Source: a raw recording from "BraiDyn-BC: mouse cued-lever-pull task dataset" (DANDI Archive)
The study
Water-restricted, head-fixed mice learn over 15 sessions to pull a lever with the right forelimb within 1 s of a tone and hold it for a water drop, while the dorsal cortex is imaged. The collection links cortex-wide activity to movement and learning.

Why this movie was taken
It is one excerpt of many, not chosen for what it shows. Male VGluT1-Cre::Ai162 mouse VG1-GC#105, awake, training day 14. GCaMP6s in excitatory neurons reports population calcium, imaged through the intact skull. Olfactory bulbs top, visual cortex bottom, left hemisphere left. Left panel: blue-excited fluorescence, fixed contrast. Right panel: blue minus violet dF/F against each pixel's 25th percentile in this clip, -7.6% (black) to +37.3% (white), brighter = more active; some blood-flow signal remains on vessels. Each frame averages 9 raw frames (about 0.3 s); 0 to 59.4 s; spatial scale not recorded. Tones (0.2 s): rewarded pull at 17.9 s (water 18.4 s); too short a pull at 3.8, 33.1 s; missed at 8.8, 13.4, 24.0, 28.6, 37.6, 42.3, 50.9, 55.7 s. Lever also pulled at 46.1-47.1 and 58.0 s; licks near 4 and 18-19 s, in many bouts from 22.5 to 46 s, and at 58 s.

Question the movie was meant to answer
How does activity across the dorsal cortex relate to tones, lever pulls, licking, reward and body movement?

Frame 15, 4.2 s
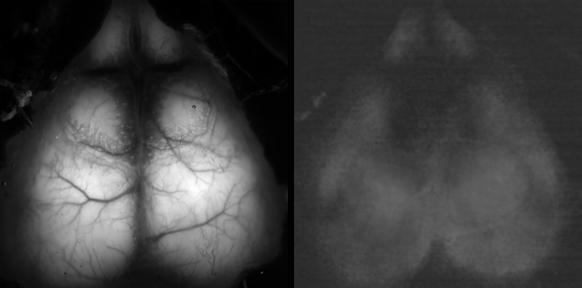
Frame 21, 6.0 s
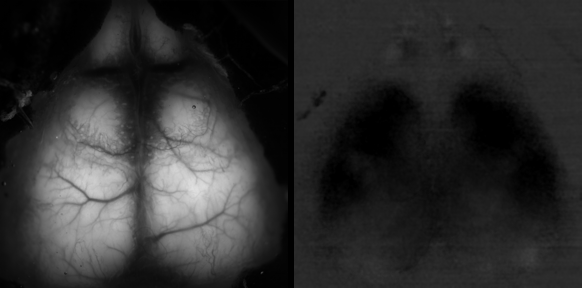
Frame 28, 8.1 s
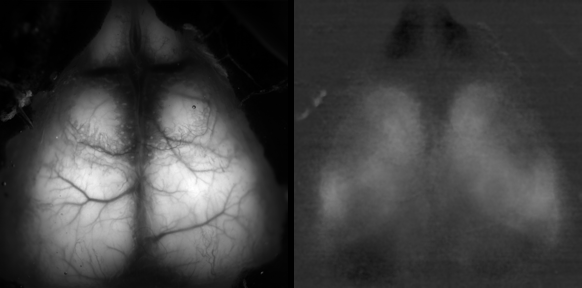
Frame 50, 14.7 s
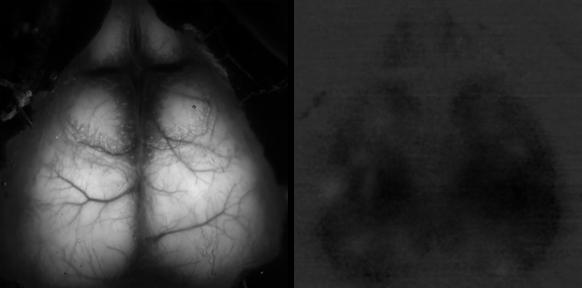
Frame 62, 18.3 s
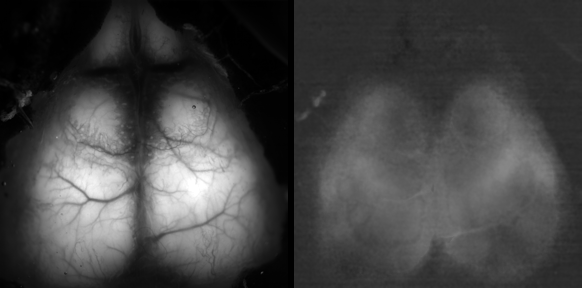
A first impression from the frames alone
The four islands active in the still mouse become the four holes in the movement map. At 1.5 and 3.3 s GCaMP6s marks two small frontal and two far-lateral islands. At 20.1 s, with both parietal patches near their peak, the darkest spots inside otherwise active cortex lie at about the same four places. Similar frontal or lateral holes appear at 4.8, 33.9, 47.4 and 59.4 s. The notes said these areas stay 'comparatively low'; the spot-for-spot match suggests one homotopic motor-sensory network that opposes the limb-trunk network. Known whisker motor and sensory cortex excite each other, which could bind the four spots. The opposition could come from regional inhibition, switching of thalamic drive, or whisking that stops during body movement; these causes are guesses. The holes are often near or above baseline, so this may be failure to join a global rise rather than active suppression.

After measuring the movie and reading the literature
Patches active at rest fade early during movement
Four small patches of mouse cortex, two frontal and two at the sides, can brighten together while the animal is still, then peak earlier than the middle of the cortex during its activity bursts and become dimmer than their surroundings, usually without falling below their own resting level.

Three things speak against the finding as written. The match is not spot-for-spot: hole centres mostly lie 9-18 px from island centres, and the frontal pair beats random placement in 0 of 5 events, the lateral pair in 4 of 5. The patches correlate positively with the parietal patches until the global mean is removed. Whisker video, an atlas and recordings from inhibitory neurons, which the proposed causes need, are not available here.

What remains is a relative hole. Two frontal and two far-lateral patches, fixed from four still frames, exceed their surroundings by 2.8-7.2% at 1.5 s and fall below them at 20, 34, 47 and 59 s. With the bright parietal and visual cortex removed from the comparison, 20 of 20 patch-by-event contrasts stay negative, two of them barely. Blue-only signal shows the holes too, so blood-flow subtraction did not make them.

Local contrast falls with body movement in 4 of 5 other movies: two sessions of this mouse and two of three other mice. In the third, an expert puller, it rises. Place matters less than it first seemed: against random mirrored sites, only 3 of 12 values are in the lowest 5%.

Opposition is not shown. In this movie the patches are never below baseline in the top tenth of parietal frames, though in one other mouse the frontal pair is below in 65% of them. Timing fits better. Around parietal peaks, the frontal pair peaked earlier in 39 of 45 and the lateral pair in 34 of 45 over six movies; in this movie the lateral pair did so in only 3 of 6. I infer a network that joins a shared rise and leaves it early. A rate-of-change model supports this strongly in one session only, and slow indicator decay or simple non-participation could give part of it.

Such a network is known: barrel-neuron spiking maps onto bilateral barrel and motor cortex (PMC5328594), and orofacial cortex parts from limb/trunk areas in a delay task (PMC8285666). The dataset paper reports that MOs returns to baseline sooner than limb and nose cortex after a pull; the passages read do not describe these patches.

Seen: co-activity, relative holes, usually earlier peaks, in six one-minute clips from four mice, with one mouse against. Untested: cause, face or whisker identity, and whether anything is actively held down. Full-rate data with face video and atlas registration, over all 25 mice, would settle it.

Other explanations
1) Active opposition or suppression, about 15%. For: partial correlations with parietal are negative in 5 of 6 movies (other3 lateral only -0.09) and ring contrasts are negative in the same 5; in other2 the frontal pair is below baseline in 65% of top parietal frames (other3: frontal 20%, lateral 10%; other4: frontal 5%). Against: raw correlations with parietal are positive in 6 of 6 movies (0.03-0.92; near zero in other4) and the main movie has 0% below baseline. Needs inhibitory-neuron imaging; cannot be run here.
2) Simple contrast: any cortex that does not join a large parietal rise looks like a hole, about 25%. For: offsets of 9-18 px, weak frontal placement test, only 3 of 12 values beyond random sites. Against: 20 of 20 contrasts stay negative without the bright cortex, and the lateral placement test passes in 4 of 5 events.
3) Display, vessel, edge or blood-flow artefact, about 5%. For: lateral islands are dim (117-121 versus 155-171 grey levels), and implied violet contrast reaches +1.3 to +3.6 at 158-160, which enlarges the hole there. Against: the same pixels become bright islands and blue-only holes remain.
4) Identity: whisker versus tongue-jaw or other face cortex cannot be separated without scale, atlas and video.

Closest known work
PMC5328594 (opened, keyword passages) is nearest: a barrel-cortex neuron's spiking maps onto bilateral barrel and motor cortex calcium signal, specific relative to a hind-limb reference region. Same: the homotopic sensory-motor network. Different: no movement holes and no timing against limb-trunk cortex. PMC8285666 (opened, passages): tongue-jaw sensory and motor cortex decreases briefly after a whisker stimulus, before limb/trunk and other areas rise. Same: orofacial pair parting from other cortex. Different: stimulus-driven, trained delay task. PMC10645427 (opened, passages): spike-triggered maps fall into motor, barrel and other patterns; facial-nerve spiking goes with RSP, M2 and PTA, a caution against reading face movement from barrel signal. PMC9671502 (opened, passages): motor-cortex inhibition about 5 s before lever pulls; not this pattern. Left as new: only the sign reversal and earlier peak of this network relative to parietal cortex in these clips.

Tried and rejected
Exact spot match: rejected. Below-baseline suppression: rejected for the main movie, not for other2 frontal. Blood-flow-subtraction cause: rejected by blue-only signal. Parietal-free ring: the sign survives, but spatial specificity reaches the lowest 5% in only 3 of 12. Raw island signal rises with movement in main, other6, other3 and other5 (+0.45 to +0.89), is flat in other4 (-0.05) and falls in other2 (-0.28), so mainly local contrast reverses. Rate-of-change model: strong in other6 only.
Processing: 9-frame averaging (0.3 s steps) cannot create spatial holes but blurs lags, and slow GCaMP6s decay could exaggerate how long the parietal signal lasts. The per-pixel 25th-percentile baseline sets zero, so 'below baseline' depends on the clip; changes over time do not. Dim-pixel damping shrinks lateral signals of either sign and cannot flip them. Excerpting: six one-minute clips, and the still frames were those the first reader picked; the still-template fit in main averages only 0.28 over still frames, so islands are intermittent, not a steady rest state. Searches did not return several well-known papers on motif or locomotion networks, so absence from print is not shown.

